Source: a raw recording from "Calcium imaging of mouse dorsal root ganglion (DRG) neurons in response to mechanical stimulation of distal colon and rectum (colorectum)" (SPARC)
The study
Mouse colorectum, spinal nerves and dorsal root ganglia (DRG, T12 to S1) were removed together and kept in 32–34°C Krebs solution. The colorectum was distended, sheared by fluid flow, then given chemicals, to characterise its sensory neurons and map them among ganglia.

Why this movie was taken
One of many recordings, not chosen for its content. It films the T13 DRG of mouse 20200124 (female, 14.8 weeks, saline group), live and still connected to the colorectum. VGLUT2 neurons express GCaMP6f (brighter when calcium rises); only a small share of a ganglion's neurons serve the colon. The file name gives the stimulus as mucosal shear (protocol 20–30 ml/min); onset times are not recorded. "lyr0" may be a focal layer; this is not stated. Top: widefield fluorescence, reduced in size. Bottom: the same field aligned, showing each spot's rise over baseline relative to its surroundings (black none, white 4%), lightly smoothed; it hides field-wide changes, and movement, focus shifts or debris can light it up. 175 frames, 0 to 34.8 s, one kept in 12, so brief events can be missed. Scale not recorded; the record's pixel size and frame rate do not fit this file.

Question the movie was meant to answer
Does calcium change in any T13 neurons during colorectal mucosal shear, and if so where and when?

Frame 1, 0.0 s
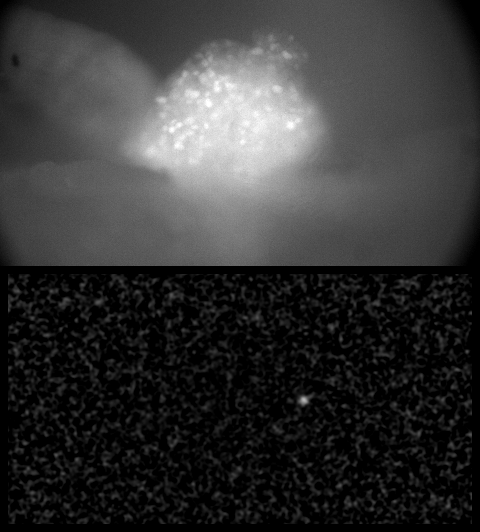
The T13 ganglion holds the cell bodies of sensory neurons whose peripheral axons run to the body wall and viscera and whose central axons enter the spinal cord. Here VGLUT2 neurons carry GCaMP6f, and they appear as many round somata crowded over the ganglion's dome and upper edge, above a diffuse glow that probably comes from deeper, out-of-focus cells and fibres. Resting brightness varies from cell to cell, but that mixes GCaMP level, depth and resting calcium, so a bright soma is not necessarily an active one.

Mucosal shear should deform colonic endings and open mechanically gated channels. If spikes follow, they travel along the spinal nerve and invade the soma, where voltage-gated calcium channels open and GCaMP brightens. Only a few cells should respond, because few T13 neurons supply the colon.

At the start the ganglion is quiet at this sensitivity except for one soma-sized spot on the flank opposite the large adjoining tissue, already some 2–3% above its baseline. Its compact, isolated shape suggests calcium raised in a single neuron rather than ganglion-wide movement, though a local focus shift could mimic it. Its rise preceded the recording and stimulus onset is unknown, so shear-evoked and spontaneous firing are both possible; how it decays or recurs will help.

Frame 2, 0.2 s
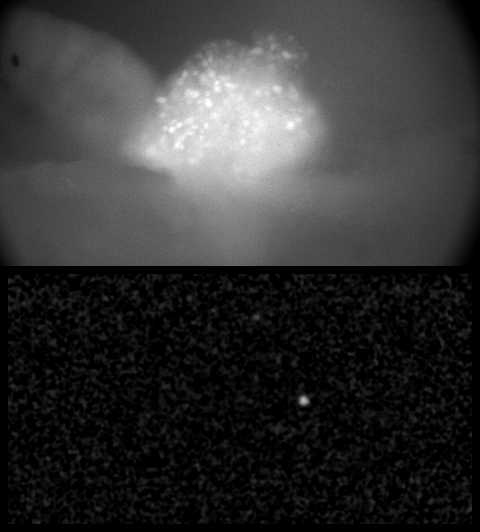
The one active neuron on the ganglion's flank is holding its calcium high: its soma-sized signal is still about 2–3% above baseline, in the same place and if anything rounder than before. Persistence across two sampled frames makes camera noise unlikely and strengthens the single-cell reading, though a local focus offset could persist just as well.

A plateau this short says little about firing. In cortical neurons, GCaMP6f signals fall over a few hundred milliseconds after a spike, but in mouse DRG somata they usually take 1–2 s to return to baseline (PMC6513768). The cell could therefore be firing steadily or just coming down from an earlier burst.

A much fainter spot, near 1%, now stands clear of the background among the somata along the ganglion's upper edge. Stronger flicker partly hid it at 0.0 s, so it has not just switched on, and it is only a candidate second cell until it grows or repeats. The other neurons show no distinct rise, so there is no sign yet of a coordinated response to shear.

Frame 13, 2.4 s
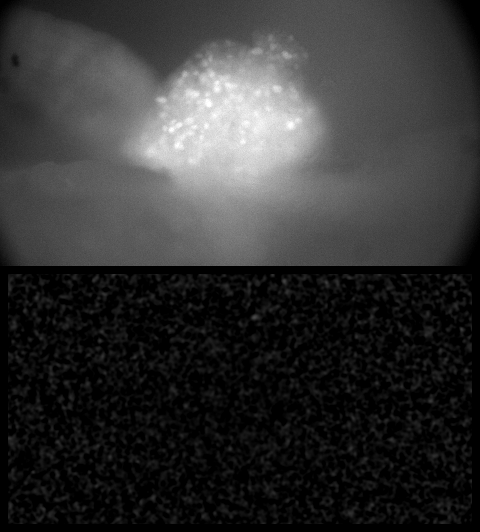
The flank neuron has finished a calcium transient and returned to baseline. Its signal rose slightly to a peak near 0.6 s, roughly halved by about 1.0–1.2 s, and faded into the background by 2.0–2.4 s, so the earlier "plateau" was really the top of this transient. The late rise suggests the last spikes came around 0.6 s or shortly before. After that, calcium entry probably stopped, while pumps in the plasma membrane and ER, helped by mitochondria, cleared the soma and GCaMP6f released its calcium. A smooth fall confined to one soma favours real activity over a focus shift. It also argues against sustained firing, fitting a brief burst or even a few spikes, though not whether shear caused them.

The candidate cell on the upper edge stays faintly detectable in the same place without growing, so random noise is less likely, but weak calcium elevation and slight misalignment both remain possible. No other neuron has joined in.

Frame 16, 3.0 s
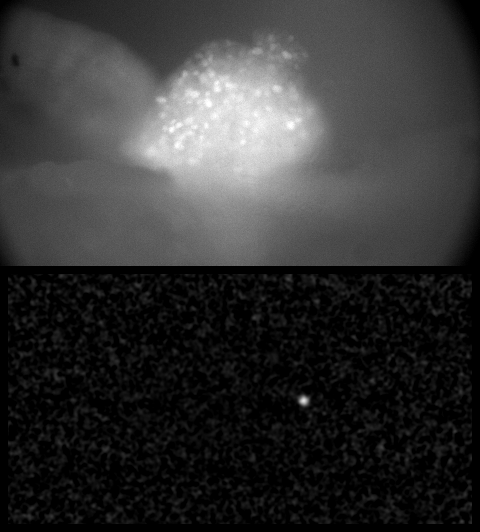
The flank neuron appears to have fired again. After returning to baseline, its soma shows no signal at 2.6 s, reaches about half height at 2.8 s and about 3.5% at 3.0 s, slightly above the earlier peak. A fast onset after a slower decay is what spike-driven calcium entry and clearance should produce, and its recurrence in what looks like the same soma, with neighbours unchanged, makes a focus shift still less likely.

The signal climbs across at least two samples. In cortical neurons GCaMP6f peaks within about 100 ms of a spike, so several spikes are plausible, but slow inward spread of calcium in a large soma could also delay the peak. Out-of-focus glow dilutes the percentage, so it cannot give a spike count.

The peaks lie roughly 2.4 s apart. That fits intermittent firing, either spontaneous or during ongoing shear; two events cannot establish a rhythm. The upper-edge candidate remains faint, and no other neuron has joined.

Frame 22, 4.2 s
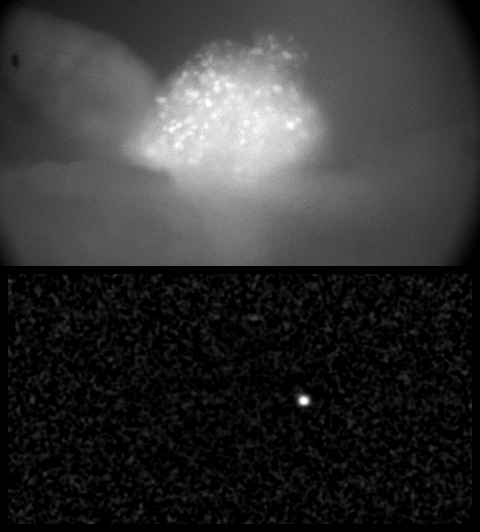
The flank neuron has fired again before clearing the calcium from its last discharge, so the new entry adds to what remained. After 3.0 s its signal fell by roughly a third, reaching a low around 3.4–3.6 s. That fits a pause in spiking while pumps and buffers removed calcium. It turned upward by 3.8 s and jumped through 4.0 s to the 4% display ceiling at 4.2 s, so the true peak may be higher.

The larger signal could come from summation alone, more spikes in this burst, or both. This upswing began only about 1 s after the previous one, against roughly 2.4 s between the first two peaks, so firing has become more frequent rather than keeping a fixed beat. Ramping shear could drive that, but so could irregular spontaneous bursting.

The upper-edge candidate is faintly detectable again from 3.6 s but does not follow the flank neuron's rise, and its elongated shape keeps misalignment plausible. No other neuron has joined, which argues against a ganglion-wide cause.

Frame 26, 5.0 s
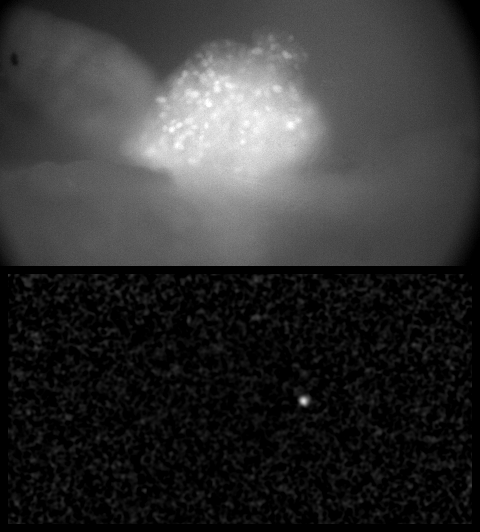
The flank neuron has passed the top of its third calcium rise and is now clearing calcium. Its soma stays at or near the display's 4% ceiling from about 4.0 to 4.6 s, dims by 4.8 s and falls to roughly 3.5% at 5.0 s. Spiking has probably slowed or stopped, so extrusion and uptake now outpace entry. The fluorescence itself, which this ceiling does not clip, keeps rising to about 7% near 4.4 s, against about 5% in the second transient. The cell therefore probably fired on past 4.2 s before clearance took over.

The neuron has not returned to baseline, so further spikes now would again add to residual calcium. The signal fades in place without spreading to neighbouring somata, which still fits one active cell.

The upper-edge candidate stays faint and steady while the flank neuron rises and falls. Another recording of this ganglion with the same layer label, made during distension, shows a similar faint elevation there that slowly fades without transients. It therefore looks more like a slow change in resting fluorescence, from bleaching, focus or calcium, than firing.

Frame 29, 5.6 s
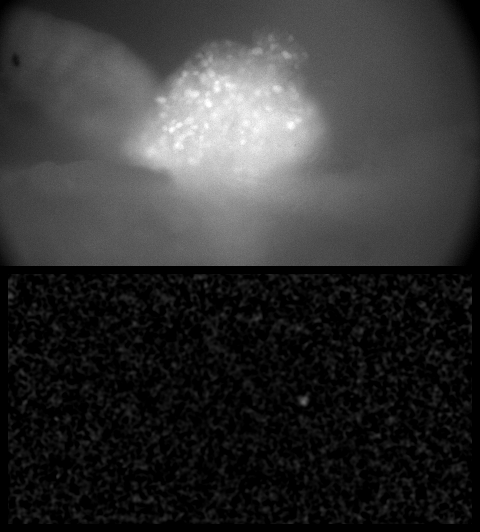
The flank neuron is still clearing calcium, with no sign of new spikes. Its signal falls at every sample, from roughly 3.5% at 5.0 s to about 1.5–2% at 5.6 s, so it halves in just over half a second. Even a small burst should have interrupted this fall, as happened after 3.4–3.6 s, although a lone spike might be lost in the noise.

The signal halves about as fast as the first transient did, so clearance has not visibly slowed after the larger calcium load. The higher third peak is therefore better explained by added calcium entry on top of the residue than by failing removal. This rate combines calcium removal with GCaMP6f's own unbinding.

The cell remains above baseline, and no other neuron shows a distinct transient. Whether shear drove the burst remains open.

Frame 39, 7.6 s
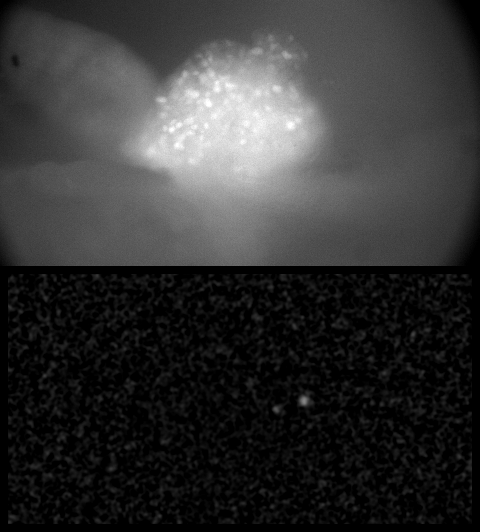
A second neuron has become active, while the flank neuron keeps firing in intermittent bursts. The flank neuron cleared almost to baseline by 6.0–6.2 s, rose to roughly 2.5–3% at 6.6 s, dipped by 7.0–7.2 s and is climbing again at about 2–2.5%. The 6.6 s peak started from little residual calcium and stayed well below the ceiling, which fits summation having helped the larger third peak. Its bursts still come at uneven intervals of roughly 1–2.5 s.

The newcomer lies three to four soma widths away, toward the ganglion's middle. In the rise map it emerges at about 6.4–6.6 s, is clear by 6.8–7.0 s and stays near 1–1.5% through 7.6 s. Its fluorescence, steady until about 4.4 s, has crept up by roughly 3% since then, without the sharp onsets of the flank cell. It does not copy that cell's dip and recovery, and the tissue around it stays constant, so scattered light or shared movement is unlikely. Gradually increasing low-rate firing could build calcium this way; a slow rise in resting calcium or local focus change is not excluded. Two cells active with different timing could share a shear stimulus, but could equally be firing spontaneously.

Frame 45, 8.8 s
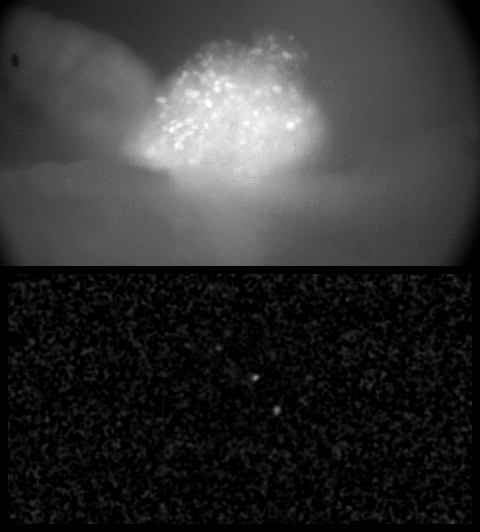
A third neuron may be joining as the flank neuron falls quiet and the second keeps accumulating calcium. The flank neuron's latest burst peaked near 2.5% at 7.6–7.8 s, roughly halved by about 8.2 s and is almost at baseline by 8.8 s, a clearance much like its earlier ones.

Meanwhile the second neuron has crept from about 1–1.5% to near 2%, becoming a rounder soma-sized spot, and shows no decay. Calcium entry has probably kept pace with or exceeded removal, so repeated spiking fits better than one brief burst, unless this cell clears calcium unusually slowly. Slow focus drift could mimic such a creep.

The possible newcomer lies further toward the ganglion's upper middle. Only a faint, diffuse patch was there earlier; it sharpens at 8.6 s and reaches about 2% at 8.8 s. Whether it decays like a transient will test it. Staggered onsets could reflect endings with different shear thresholds or sites, or independent spontaneous firing.

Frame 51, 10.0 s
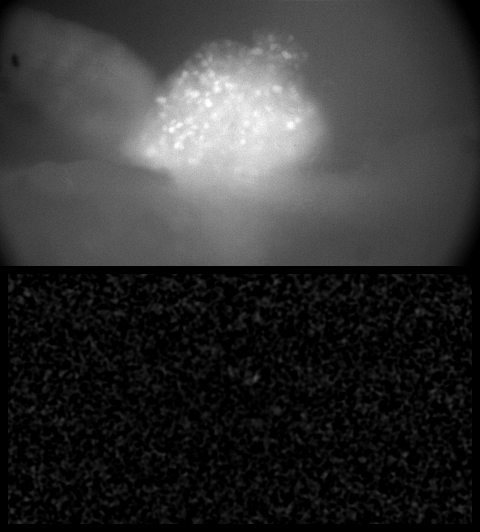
The second and third neurons are now clearing calcium while the flank neuron stays at baseline. The second fades gradually from about 2% at 8.8 s to a faint trace at 10.0 s, ending its slow accumulation, though its fluorescence is still above the level it held before about 4.4 s. The third peaks at about 2–2.5% around 8.8–9.0 s, then declines to about half that. Its quick rise and slower fall pass the test set earlier, so a real transient is now more likely than not.

Both cells take about 1 s or slightly longer to halve, roughly twice as long as the flank neuron. Scattered late spikes could prolong their decay, or these somata may clear calcium more slowly; the signal cannot separate the two.

Their falls overlap while the flank neuron stays silent. A weakening shear drive could explain that, but so could chance pauses in independent firing. A shared focus drift could also fade both spots, although their different onsets argue against it as the whole cause.

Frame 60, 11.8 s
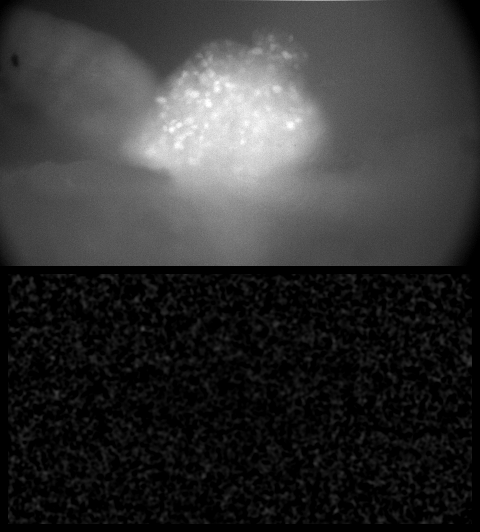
The ganglion has fallen almost silent, broken only by one small discharge of the flank neuron. The second and third neurons complete their clearance, but slowly: their remnants at 10.0 s linger faintly and sink into the background by about 11.0 and 11.4–11.6 s. Neither brightens again, so neither shows signs of sustained firing.

At 11.0–11.2 s a compact spot of roughly 1–1.5% lights the flank neuron's own soma. It is absent at 10.8 s, dimmer by 11.4 s and nearly gone by 11.6 s. This abrupt onset and quick decay match the cell's larger transients in miniature, so a real transient is likely. In mouse DRG somata GCaMP6f can resolve single spikes, which usually raise it by more than 3% (PMC6513768). Out-of-focus glow dilutes the percentage here, so a few spikes, perhaps one, could explain it.

It came about 3.5 s after the cell's previous peak, the longest gap so far, and was its weakest event. Weakening shear, adaptation of the ending or chance variation in spontaneous firing could each reduce firing this way.

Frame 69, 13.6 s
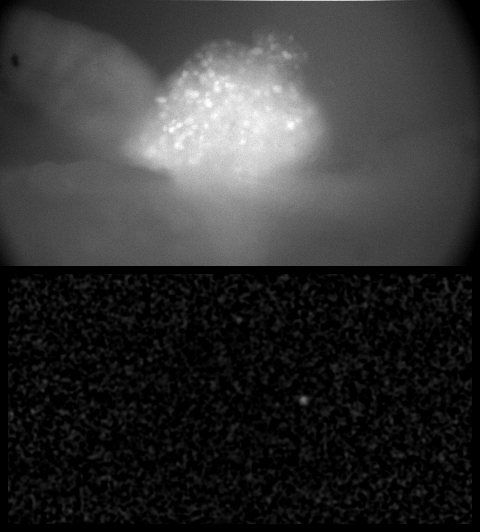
The flank neuron has most likely fired again after about two seconds of silence, and it did so alone. No soma stands out from the background from 11.8 to 13.2 s. By 13.6 s a compact, soma-sized spot of about 2% is present at, or very near, this cell's place on the flank. Calcium therefore rose within about 0.4 s from a cleared baseline, so fresh entry during a short burst explains it better than summation. Whether 2% is the peak is unknown, because no decay has been seen yet.

The event is larger than the weak one at 11.2 s and follows it by roughly 2.4 s. The cell's firing is therefore not simply fading out, which weakens steady adaptation of its ending or steadily falling shear as explanations, though neither is excluded. The second and third neurons stay silent, so the flank neuron does not need their activity to fire. An irregular intrinsic discharge fits, as does a lower threshold to ongoing shear.

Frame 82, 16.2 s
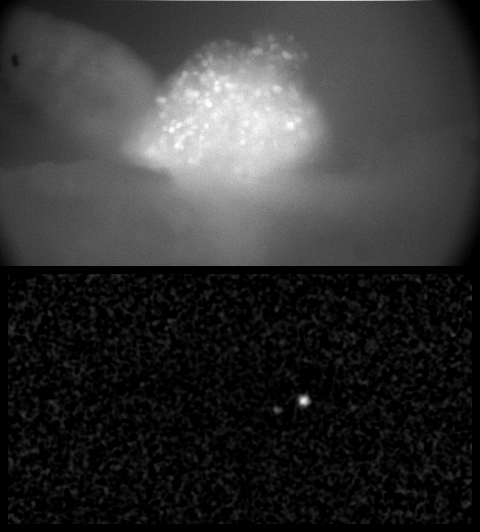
The flank neuron has completed one burst and begun a larger one, and the second neuron is probably active again. The flank cell's signal peaked near 3% around 14.0 s and sank into the background by 14.8 s, confirming the 13.6 s event as a transient with this cell's usual quick clearance. It reappeared at about 1% by 15.4 s, then climbed through roughly 3% at 15.8 s to near the 4% ceiling at 16.2 s. A climb of about 0.8 s suggests continued spiking rather than one spike. Because it started from a cleared baseline, the large third peak may have needed less help from residual calcium than I argued earlier.

By 16.2 s a spot near 1.5% marks the second neuron's place, absent at 15.8 s. Scattered light is unlikely, since the flank cell's equally bright peak at 4.2 s lit nothing there. Near-simultaneous activity could reflect renewed shear reaching both endings, but coincidence remains possible; the third neuron stays silent.

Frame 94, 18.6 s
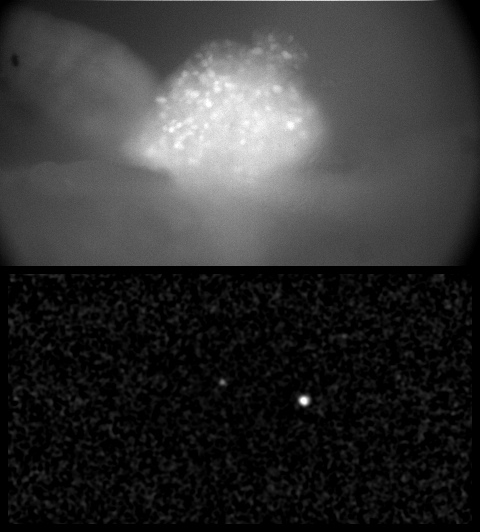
The flank neuron has shifted from brief bursts to its longest discharge so far. Its signal dipped to about 3% at 16.4–16.6 s, reached the display's 4% ceiling by 16.8–17.0 s and has stayed there through 18.6 s. The fluorescence itself, which this ceiling does not clip, fluctuates around 5–8% above baseline without a steady fall. At this cell's half-second clearance a single burst would have decayed severalfold by now, so continued spiking is more likely. In other DRG recordings calcium signals from single spikes merge at high firing rates, so this plateau cannot give a spike count (PMC6513768).

The second neuron peaked near 2% around 16.6–16.8 s, then fell to about 1% by 17.4 s and a trace by 17.8 s. Halving in roughly 0.6–0.7 s, it can clear calcium faster than it did earlier, so scattered late spikes are a better explanation for that slower decay.

A fourth neuron has probably joined. Its spot lies about four soma widths from the third neuron's place, toward the large adjoining tissue. It emerged at about 17.0 s, peaked near 2% around 18.2 s and is weakening, while the third neuron stays silent. The flank–second–third order of 6.6–8.8 s has therefore not repeated. A shared mechanical drive could still recruit different endings on each occasion, but independent spontaneous firing fits at least as well.

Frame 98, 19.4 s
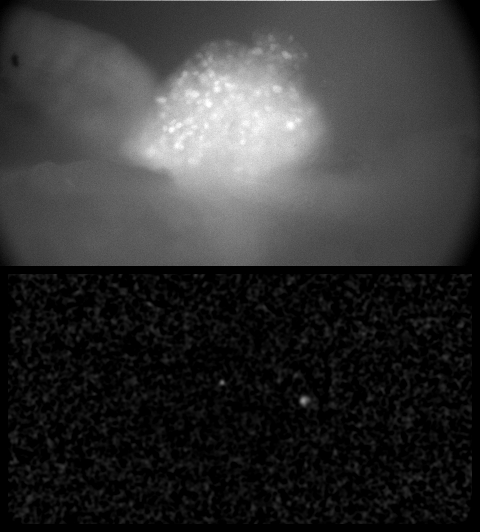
The flank neuron's long discharge has slackened or ended, and removal of calcium now outpaces entry. Its soma leaves the ceiling around 18.8 s and falls through roughly 3–3.5% at 19.0 s to a little over 2% at 19.4 s. The decline is smooth at this sensitivity, with no fresh rise, and halves in roughly 0.7 s. That is within the range of this cell's earlier transients, though toward its slow end. Mostly undisturbed clearance explains it, with perhaps a few trailing spikes; so prolonged a load has not visibly impaired the pumps or left mitochondria returning much stored calcium.

The fourth neuron's spot only weakens slightly, to about 1.5%, and has outlasted its peak by more than a second. Low-rate firing could sustain it, though a slight focus change is not excluded. The second and third neurons stay silent, so activity is subsiding unevenly rather than switching off together, as expected if each ending or cell sets its own firing.

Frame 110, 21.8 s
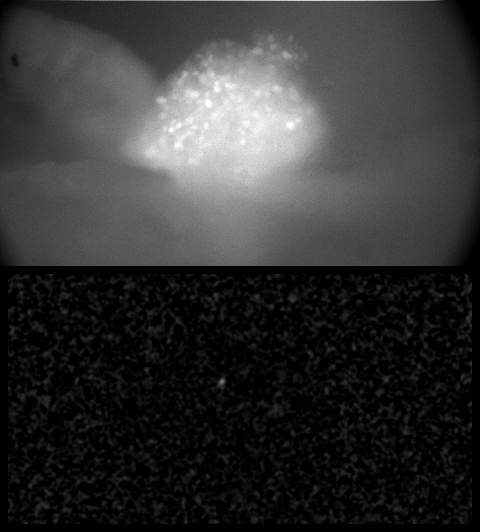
The flank neuron has finished its long discharge and cleared its calcium, leaving only the fourth neuron clearly active. The flank soma falls from about 2% at 19.4 s to roughly 1.5% at 19.8 s and a trace by 20.2–20.6 s, then stays at baseline. Prolonged mitochondrial release or slowed pumps should have left a longer tail. This long load therefore left no visible lasting impairment of clearance.

The fourth neuron's spot lingers at about 1.2% until 19.8 s, rebrightens from 20.0 s to nearly 2.5% around 20.8 s, and weakens to about 1.6% by 21.8 s. This second rise suggests renewed spiking rather than one slow decay, although the spot is tighter than the flank neuron's, so a small soma or a local focus or alignment shift remains possible. The two cells' opposite trends argue against one drive acting equally on both; separate endings with different sensitivity, or independent spontaneous firing, fit better.

A faint signal reappears at the second neuron's soma from 21.4 s. It is still barely above the background, so it is only a possible start of renewed activity.

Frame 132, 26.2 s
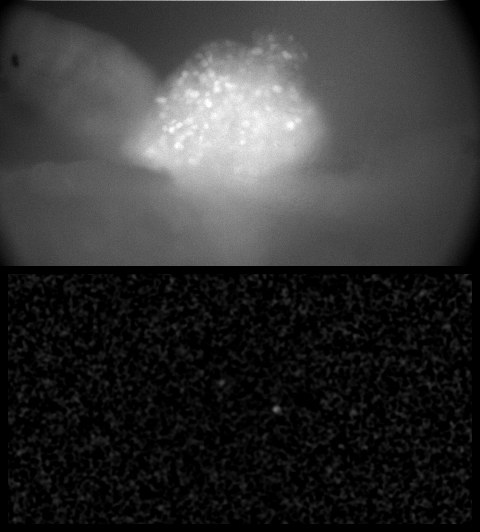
The second neuron has become the ganglion's main active cell, in its longest discharge so far, while the flank neuron stays almost silent. The second cell's soma lights up from about 22.0 s and reaches roughly 1.7% by 22.4 s, dips at 23.2 s, then climbs to just over 2% by 25.8 s and eases to about 1.5% at 26.2 s. It has halved within 0.6–1.1 s before, so staying raised this long implies repeated spiking.

The fourth neuron dims to about 1.3% at 22.4 s, then peaks near 2.5–3% at 23.0–23.2 s, its strongest event, and fades to a trace by 25.4 s, halving in about 1.1 s. It peaks just as the second dips, which argues against a shared focus change. The third neuron remains silent.

The flank neuron gives one small event of about 1%, rising at 23.0 s as the fourth neuron also climbs and gone by about 23.8 s. Such coincidence could reflect a shared drive, but a single instance may be chance. Otherwise the cells keep separate time, and the flank cell is no longer the first or strongest, which weakens the idea that it simply has the lowest threshold to shear. Independent spontaneous firing fits better, though shear shifting between separate receptive fields remains possible.

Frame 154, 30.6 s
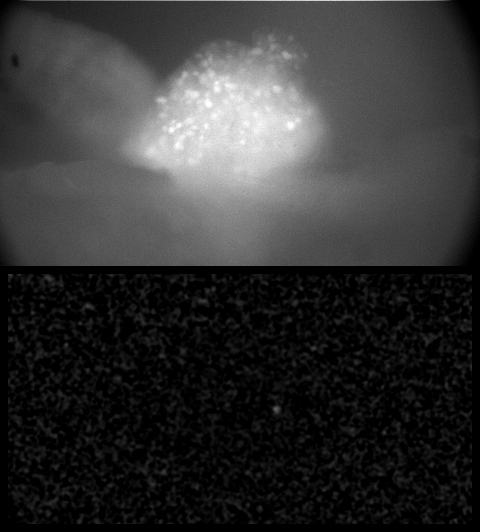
The second neuron has ended its longest discharge, and the four active cells now give small, brief events, some overlapping. The second cell dips at 26.4 s, returns to about 2% at 26.8 s, halves by about 27.7 s and is at a trace by 28.4 s. Such normal clearance after about 5 s of elevated calcium suggests that spikes sustained the plateau, rather than slow removal. It rises again alone from 30.2 s, to about 1.3% at 30.6 s.

The third neuron, silent since about 11 s, lights up at 27.2–27.4 s and reaches 1.5–2% at 27.6 s, as the second is falling. It stays raised to 28.2 s and fades by about 29–30 s. The fourth brightens weakly, to about 1%, at 26.4 s and again at 28.0–28.2 s. The flank neuron rises to about 1% at 27.4–27.6 s, almost together with the third, then to about 1.3% at 29.0–29.2 s, and is gone by 30.0 s, as its half-second decay predicts.

The flank cell thus keeps its ability to fire but is far weaker than at 17–18.6 s. Falling shear, adaptation of its ending or irregular spontaneous firing could explain this. The near-simultaneous onset of the flank and third neurons could be a shared input or chance. The changing order and absence of new responders favour mostly independent firing over one synchronous drive, but do not exclude shear.

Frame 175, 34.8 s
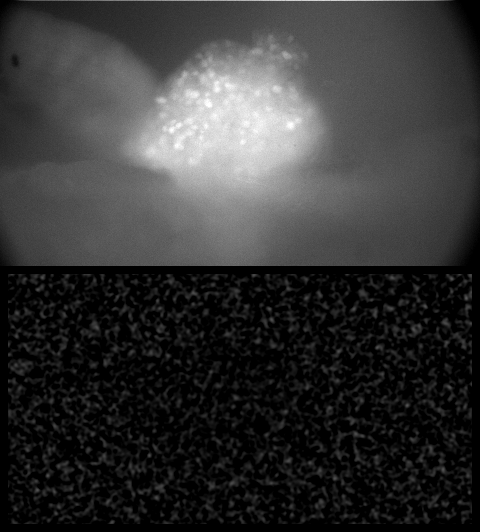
The ganglion winds down to near silence through small, separate discharges. The second neuron's soma dims from about 1.3% at 30.6 s to 0.8% at 31.2 s, returns to about 1.2% at 32.0 s and falls to a trace by 32.8 s, with a faint flicker near 33.6 s. This fall and return suggest small calcium entries, each perhaps a few spikes, with clearance between them. The flank neuron gives one more weak event of about 0.8% between 32.8 and 33.4 s, its faintest. At the fourth neuron's place a spot of about 1.2% appears from 33.6 s and fades through 34.4 s; lasting several samples in a known active place, it is probably a weak discharge. The third neuron shows no event. Background flicker is stronger at 34.8 s, so a weak signal could be hidden.

Over the recording, calcium rose repeatedly in probably four neurons, with shifting order and no convincing further responder. Waning shear, adaptation or a chance lull could explain the late quiet. Without stimulus timing, these cells cannot be called shear-responsive, or even confirmed as colonic.

